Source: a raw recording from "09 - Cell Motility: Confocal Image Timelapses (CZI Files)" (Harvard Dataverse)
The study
Live cells carrying a constitutive red reporter were imaged hourly in hydrogels (3D culture inferred) under Control, Stiff and CondMed conditions, inferred to mean untreated, gel stiffening and conditioned medium. Each had three gels with three fields per gel, in four sessions. Species, cell type and gel composition are not stated.

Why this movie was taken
It is one recording of a collection made for cell tracking, not chosen for what it shows: Stiff, gel 1, field 3. Both panels show one 639 µm field (1.07 µm/pixel; 10x/0.30 confocal). Left, grey: red reporter, maximum projection of 27 planes (nominal step 5.67 µm), so depth is lost. Right: the same signal in red over middle-plane brightfield, used by the authors to track gel drift. Nine frames, 1 h apart, span 8 h, labelled hours 37-45 (file clocks suggest about 2 h later); hour 0 and treatment timing are unknown. Drift in xy and focus is uncorrected; whole-field shifts are gel or stage drift, and cells can brighten or fade by changing depth. Brightfield also shows objects outside the imaged depth; large round outlines are unidentified. Contrast is fixed within the movie; brightest parts saturate.

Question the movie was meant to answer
Do the cells move or change shape within the gel over these hours, once shared drift is discounted?

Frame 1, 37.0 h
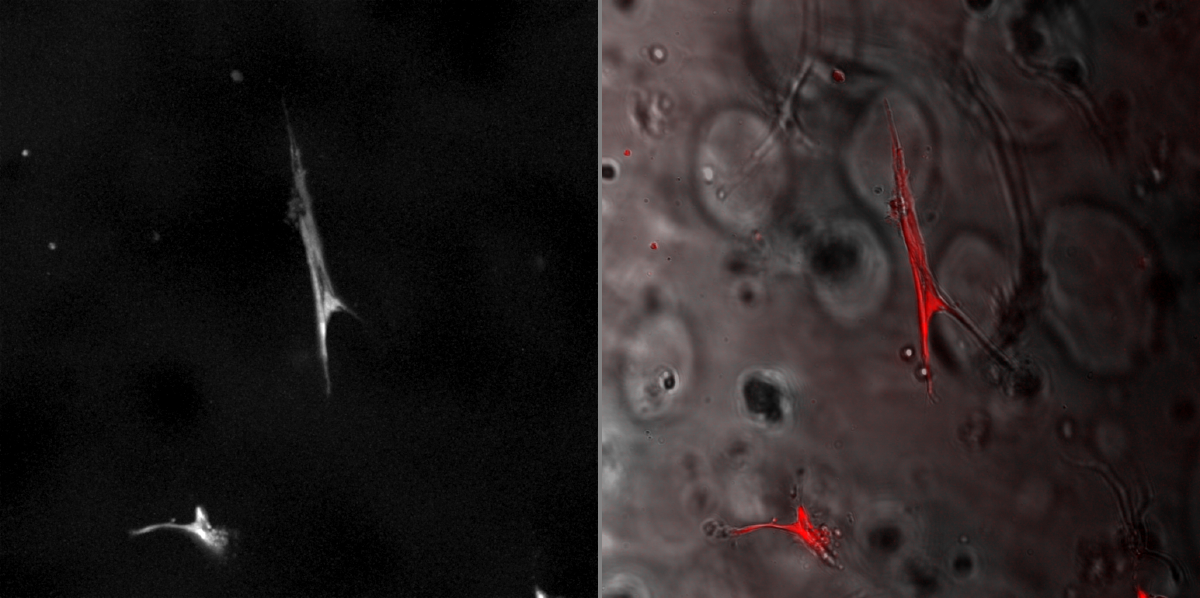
Mesenchymal-looking cells, probably fibroblast-like although their type isn't given, sit embedded in a hydrogel, probably stiffened, with long protrusions extended into it. In other 3D gels, such cells extend actin- and microtubule-supported processes, anchor them through integrins if the matrix offers ligands, and pull with actomyosin. To advance, they must also release the rear and squeeze through or degrade the mesh, so stiffening can strengthen traction yet tighten confinement. The constitutive reporter marks cell bodies and processes, not adhesion, force or the activity of any pathway, and hourly imaging asks whether these cells travel or only remodel their arms.

At 37 h, two cells are well spread and polarised. The upper one is a spindle about 320 µm long in projection, with lengthwise striations suggesting aligned bundles or folds, and a short side branch about a third of the way up from its lower end. In brightfield that branch continues beyond the detectable reporter to a granular cluster, so it may be a thin process or a track in the gel. The lower cell is compact, with one long arm and a rough, knobbly opposite side that could be blebs, ruffles or attached debris. A third cell just enters at the field's edge. Unlabelled strands nearby could be dim cells, remnants or matrix channels. One frame cannot establish movement.

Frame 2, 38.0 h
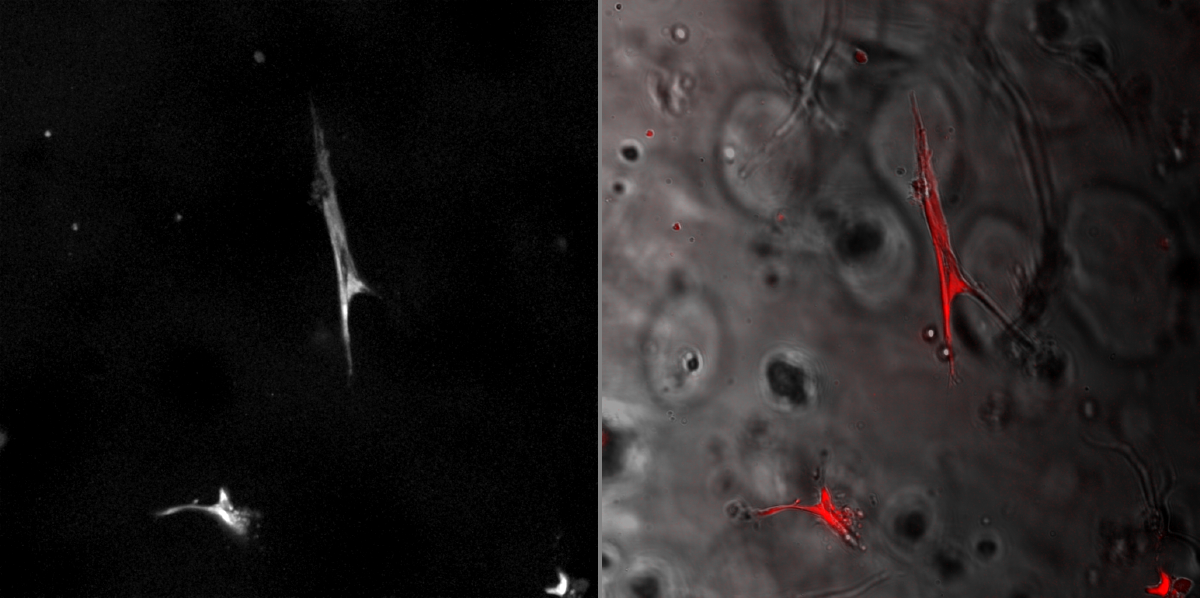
Over this hour the cells mostly hold their positions. Reporter-positive specks, the brightfield objects and both cell bodies share one displacement of about 30 µm, so the gel or stage carried them and this is not migration. The spindle's side branch, its lower end and the lower cell's long arm keep nearly the same relation to neighbouring landmarks, as expected if their adhesions or confinement by the gel persist.

The possible exception is the spindle's faint upper tip, which ends roughly 15 µm short of where shared drift would put it. A modest actomyosin-driven retraction could do this, but so could the thin process dimming below detection or tilting in depth. The lower cell's rough side still carries rounded bumps, more distinct now; blebs, vesicles or attached debris remain possible, and focus may have sharpened them. Drift has also brought more of the third cell into view, so its apparent growth is not evidence of spreading.

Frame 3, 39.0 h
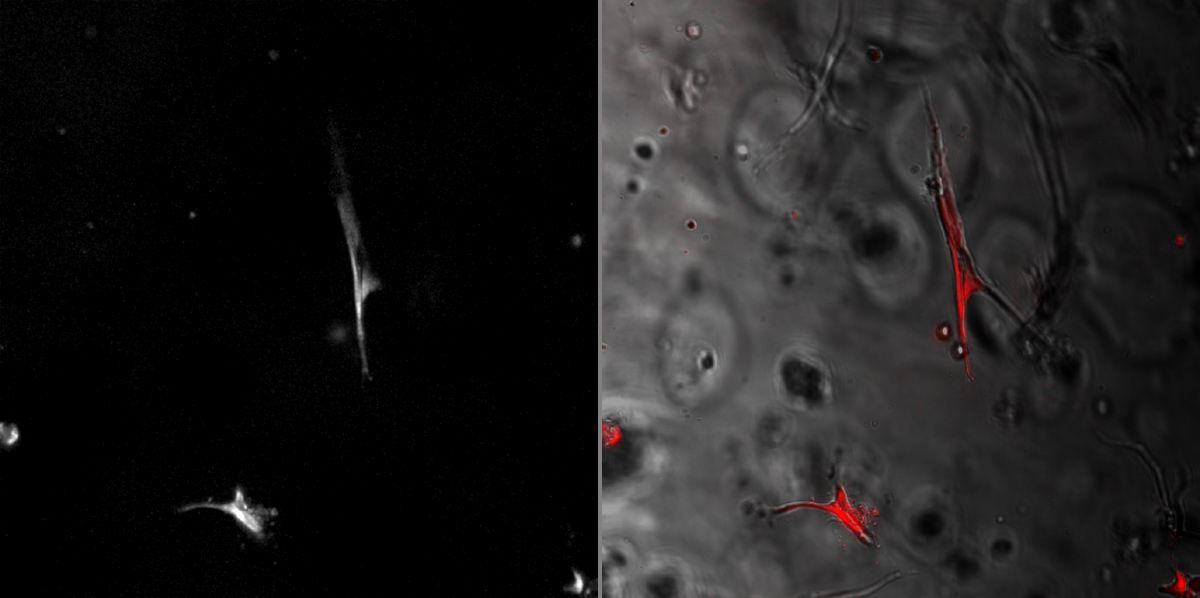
Neither main cell has crawled over this hour. Small reporter-positive specks, brightfield landmarks and the cell bodies all share a displacement of roughly 15 µm, so the gel or stage moved again. The spindle keeps its straight axis, its lower end and the branch toward the granular cluster, consistent with stable anchorage or with confinement by the stiffened gel; the frames cannot separate these.

The spindle's reporter fades most toward its upper end, yet its brightfield outline still reaches about as far as before, allowing for drift. This weakens the retraction I suggested earlier and favours dimming, probably because that thin process shifted toward the edge of the imaged depth. A cell in a separate control gel of this session also dims this hour, so part of the fading may be shared by the whole experiment.

The lower cell's arm tip fades strongly too, to about a third of its displayed signal, but a thin strand still joins it to the neighbouring granules. Its blunt spike and rough side persist, so the bumps look longer-lived than individual blebs, which usually last minutes, although hourly frames cannot rule out renewal. A compact reporter-positive body has drifted farther into view at the opposite edge from the third cell.

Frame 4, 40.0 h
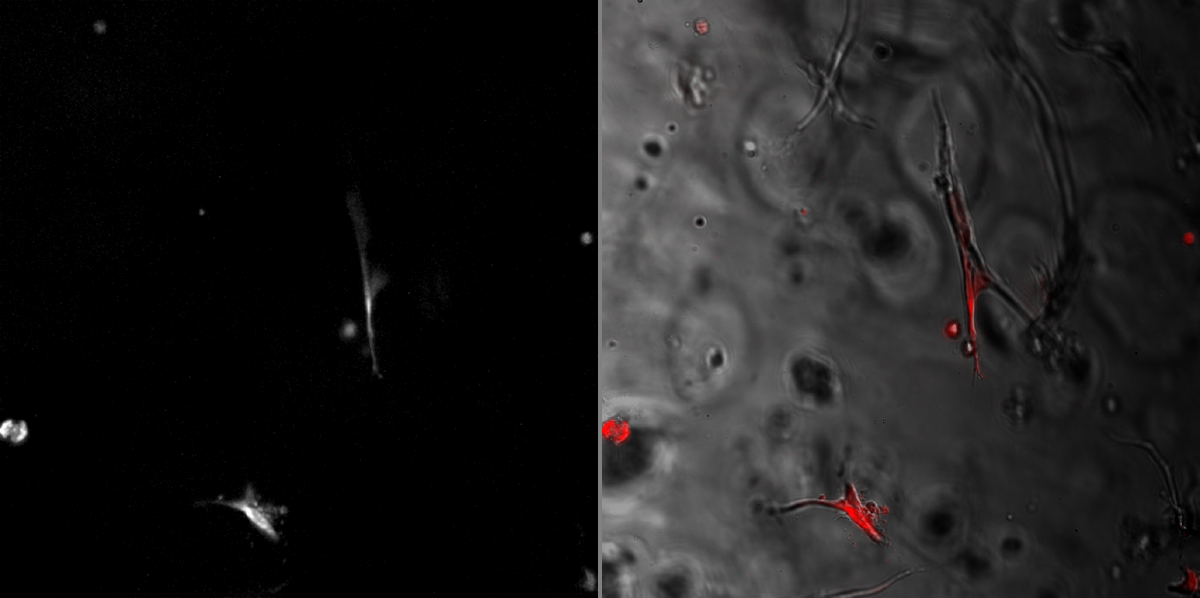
Both spread cells hold their places this hour. Specks, brightfield landmarks and cell bodies share a shift of about 10 µm, so I still see no crawling. The spindle keeps its full brightfield outline and its link to the granular cluster, although its reporter dims along the upper half and side branch. The lower cell's arm likewise loses reporter toward its tip while staying intact in brightfield.

Some specks vanish as others brighten, including the round body beside the spindle. This unequal change favours a depth shift over bleaching or falling expression, and strengthens the case against retraction.

The lower cell's bumps now show as rounded outlines in much the same arrangement, with fine hairs along its edge. Persistent vesicles or attached debris therefore look likelier than cycling blebs; the hairs could be filopodia or retraction fibres.

The compact body at the edge is now almost fully in view: roughly 31 by 21 µm and without obvious arms, it consists of two unequal lobes divided by notches on both sides, with a dimmer, grainy middle. It could be a late-dividing cell, an unspread cell or a fragmenting, dying one, and one view cannot decide.

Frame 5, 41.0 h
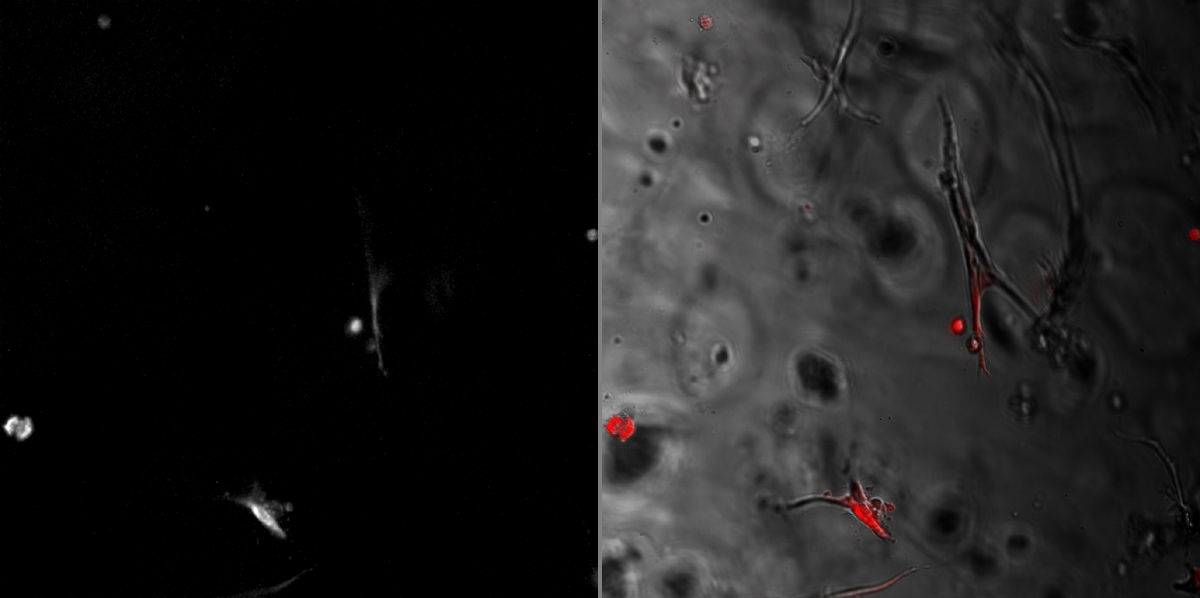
The spread cells hold position, with no crawling resolved this hour. Cell bodies, specks and brightfield landmarks share a shift of only 6-7 µm, and the spindle keeps its knotted upper shaft and its link to the granular cluster. Adhesion or confinement could still explain this.

The spindle and the lower cell's arm lose more reporter while their brightfield outlines persist, so neither shows clear retraction. Meanwhile, the round body beside the spindle brightens, and a strand at the lower edge, already present in brightfield, now carries clearer reporter along its length. These opposite changes favour a continuing depth shift. That strand is probably another elongated cell's process, so some strands that look unlabelled may be cells outside the imaged depth.

The lower cell's bumps again keep their arrangement, favouring persistent vesicles or debris. The compact body stays rounded and lobed without separating into two; since mitotic rounding often lasts about an hour, division looks somewhat less likely than a resting or dying state.

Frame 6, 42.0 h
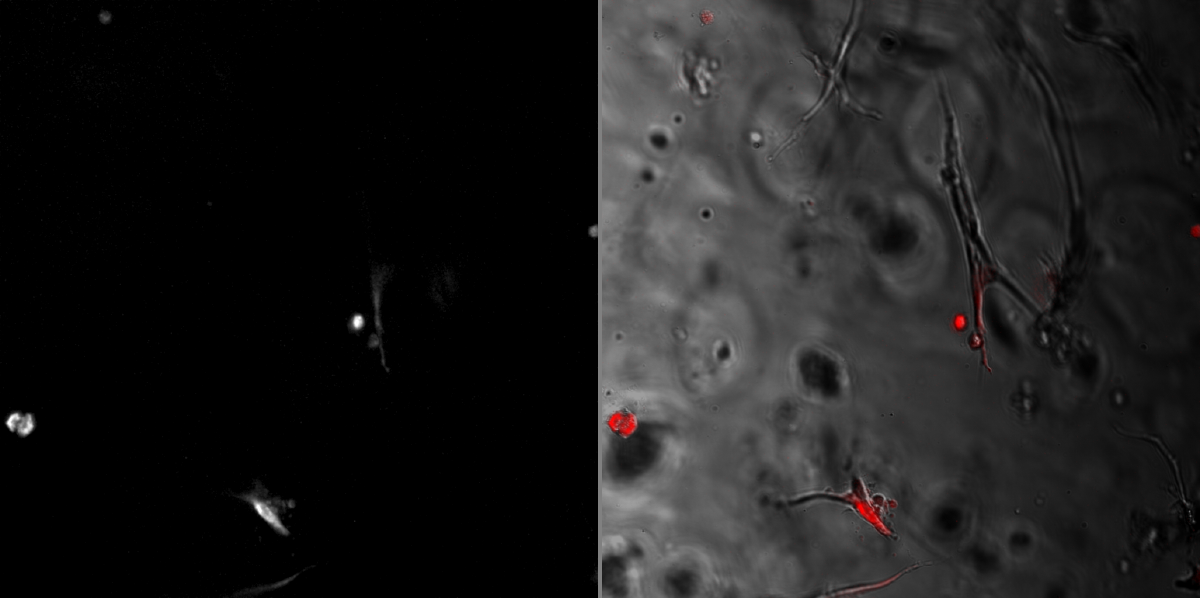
The spread cells still show no crawling: cell bodies, specks and brightfield landmarks share a shift of only about 4-5 µm, and the spindle keeps its knot and its link to the granular cluster. The lower cell's arm and bumps also hold their arrangement, so anchorage, confinement or low motility remain equally possible.

Two thin ends can be followed farther in brightfield than an hour ago. The spindle's upper tip reaches perhaps 10-15 µm farther, and one leg of the branched strand above is traceable some 30 µm farther. Neither is new ground: the spindle's tip reached about as far at 37 and 39 h, and the leg could be followed at 37-39 h to the same small end spot, which stayed in place when the strand leading to it grew faint. Cells can extend processes this fast, by actin-driven protrusion, but an existing thin process coming back into focus is the simpler reading.

The spindle's further reporter loss fits a continuing depth shift, while retraction is even less likely.

The compact body keeps its two lobes, its notches and its roughly 31 by 21 µm size, without dividing or spreading, which makes completing division less likely but does not separate rest from death.

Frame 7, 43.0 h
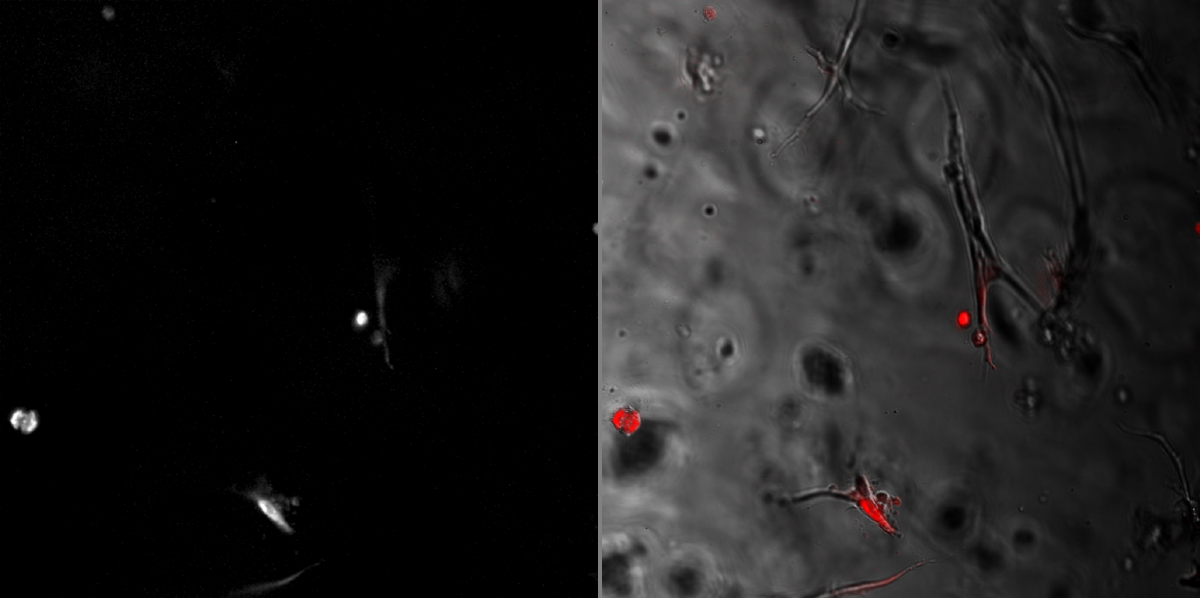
The spread cells neither crawl nor visibly reshape this hour. Cell bodies, specks and brightfield landmarks share a shift of about 4-5 µm, and the spindle's knot and its link to the granular cluster move with them, as do the lower cell's arm and bumps.

The spindle's upper tip and the long leg of the branched strand advance no farther once drift is discounted. The leg stays traceable to the same end spot, which fits an established process seen in focus rather than a growing one.

Faint reporter now shows around the branched strand's junction, and is slightly clearer in the bristly patch beside the granular cluster. This favours the branched strand being a cell and the patch being cell material; the bristles could be filopodia or retraction fibres. Whether they are coming into the imaged depth is less certain, because already bright bodies, including the lower cell and the compact body, also brighten by about a tenth.

The compact body keeps its notched, two-lobed form without separation or arms, so rest and death remain unresolved.

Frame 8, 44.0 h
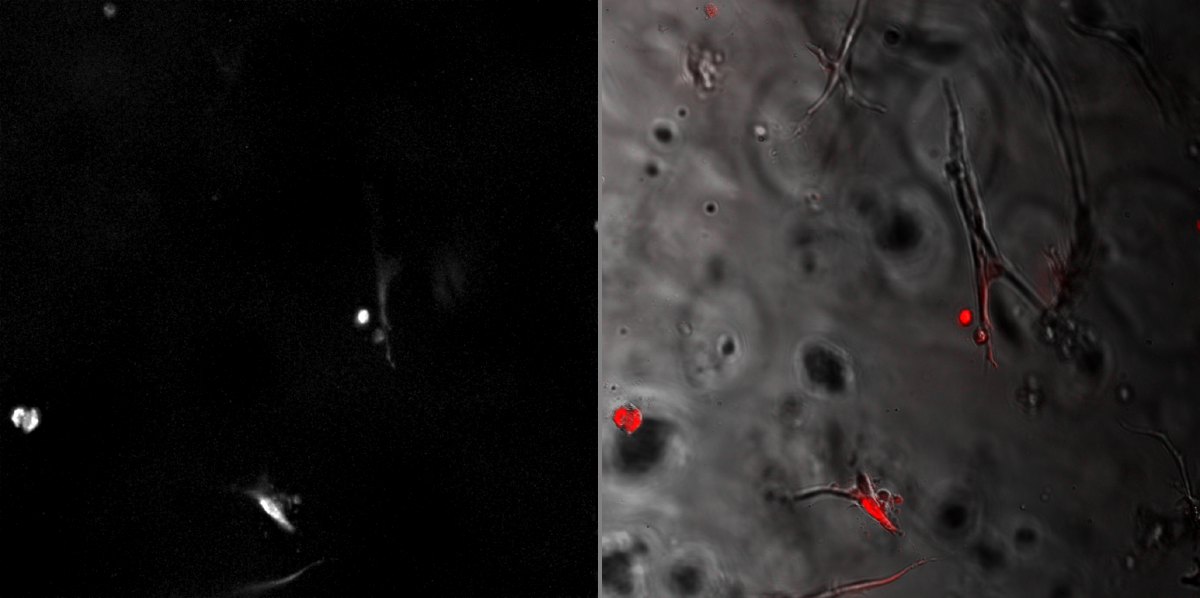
The spread cells hold their places: cell bodies, specks and brightfield landmarks share only about 3 µm of shift, and the spindle's branch and the lower cell's arm and bumps keep their arrangement.

The branched strand's long leg is now traceable about 25-30 µm less far in brightfield, while its shorter leg keeps its length. The small spot marking its far end stays in place, about 110 µm from the junction, and the strand between was similarly faint at 40-41 h. A thin process slipping out of focus explains this better than withdrawal by actomyosin, which should carry the end back toward the junction.

Reporter rises almost everywhere this hour: the compact body and the lower cell gain about a fifth to a quarter, the spindle recovers slightly, and the background lifts. Cells in other gels of the session brighten too, so this is probably a change in illumination or detection rather than stronger expression. Faint reporter along the branched strand's junction still supports a cell, but its brightening is weak evidence of movement in depth.

The compact body keeps the same two unequal lobes and the same cleft, without separation. A furrow that does not progress argues against division; a resting cell or a fragmenting, dying one remains possible.

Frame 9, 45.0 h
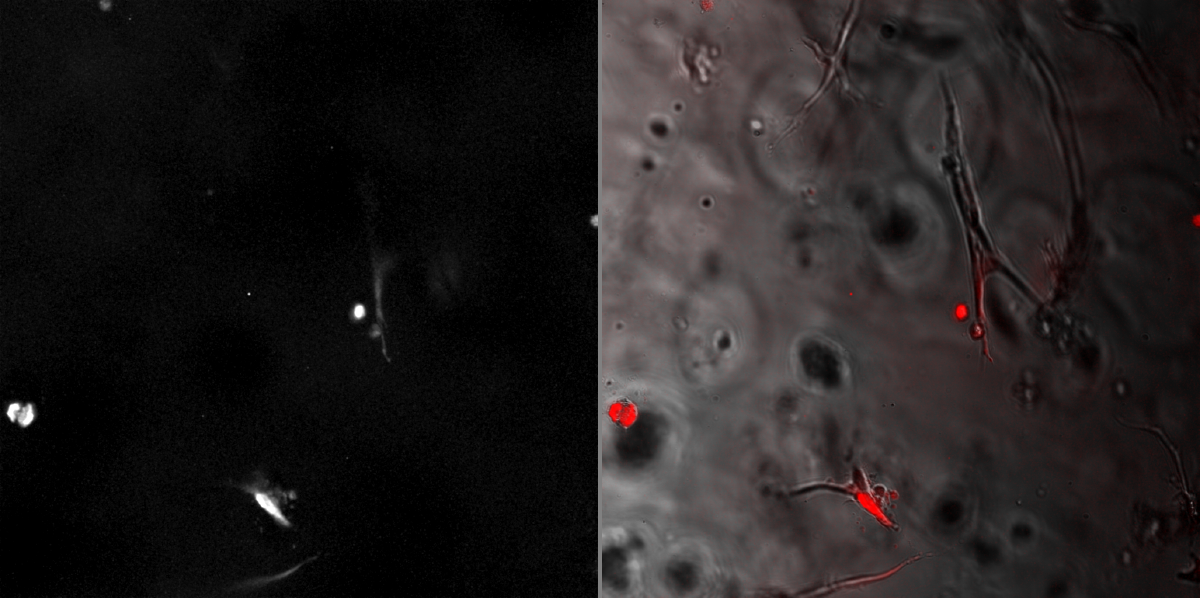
The spread cells end the series in place: cell bodies, specks and brightfield landmarks share a shift of about 6-7 µm, and the spindle's branch and the lower cell's arm and bumps keep their arrangement.

The branched strand's long leg is traceable roughly 25 µm farther again, to the same end spot as before. Repeated extension and retraction along one path is possible, but a tilted process moving through focus is simpler.

The spindle's lower process regains some reporter, yet so do the lower cell and the compact body, the background, and cells in separate gels of the session. The gain is therefore probably instrumental in large part and says little about the spindle's own state or expression. Its upper shaft stays far dimmer than at 37 h, so the local loss, probably from a depth shift, has not reversed.

The compact body keeps its size, its cleft and its joined lobes, so completed division is not supported.

Over these 8 h, then, drift explains nearly all displacement, with no clear lateral migration or lasting shape change. Strong adhesion, confinement or low motility could each explain this. Three spread cells in two control fields of the same session stay put as well, so nothing here ties the stillness to stiffening.

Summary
Elongated, probably mesenchymal cells sit in a probably stiffened 3D gel with long processes extended. From other work, such cells hold on through adhesions, pull with actomyosin, and advance only by releasing the rear and squeezing through or degrading the mesh. Here they mostly stay put. Cells and landmarks drift together, fast at first (about 30 µm from 37 to 38 h), then usually 3-7 µm per hour from 41 h; a neighbouring field of the same gel drifts at similar rates. The spindle keeps its axis, knot and branch, and the lower cell keeps its arm and bumps.

Reporter fades along the spindle, most strongly from 37 to 41 h, while its brightfield outline persists and the neighbouring round body brightens, which favours a local depth shift. On top of this, signal and background dip around 41-43 h and rise by 45 h in other gels too, probably an instrumental change. A branched strand's long leg comes and goes in brightfield, but its end spot stays in place throughout. A compact body, in view from 40 h, keeps two joined lobes and an unchanging cleft, without dividing.

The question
Largely answered for movement across the field: once shared drift is discounted, the spread cells show no clear lateral migration and no lasting shape change. Comparing 37, 41 and 45 h shows this best: the spindle, lower cell and brightfield landmarks all move about 70-75 µm in nearly the same direction, and the two cells keep their relative positions to within about 3 µm. The gel is not perfectly rigid: the area around the branched strand slides some 9 µm relative to them, together with neighbouring objects. Smaller displacements, movement in depth and changes between hourly frames remain unresolved. The branched strand's leg at 42-45 h is not good evidence of protrusion and withdrawal, because it was already traceable to the same spot at 37-39 h. Spread cells in two control fields are equally still, so low motility cannot be attributed to stiffening, nor can adhesion be separated from confinement.

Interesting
1. The spindle loses nearly all reporter from its upper end while its shaft stays sharp in brightfield (37-41 h). A control-gel cell roughly halves over the same hours and recovers by 45 h, whereas the spindle recovers only to about a third, so a local loss remains. I favour a depth shift, but a cell in focus at the middle plane should lie inside the stack unless the channels or depths are offset. Reporter loss from a failing cell is possible, although uneven fading argues against simple leakage. Confidence is low; check the raw planes and laser record, and add a viability dye.

2. The spindle's branch stays linked to a granular cluster beside a bristly, faintly reporter-positive patch (clearest at 44 and 45 h). This could be cell-cell contact, a shared matrix track or remnants of a dead cell. The link is clear, its nature uncertain; membrane, actin and matrix labels at higher resolution would help.

3. The lower cell's rounded bumps persist for hours, longer than typical blebs, and the compact body's cleft stays unchanged from 40 to 45 h, too long for a furrow in progress. Vesicles or debris, and a resting or dying cell, are likely, with moderate confidence; minute-scale imaging with membrane and annexin V labels would test turnover and death.

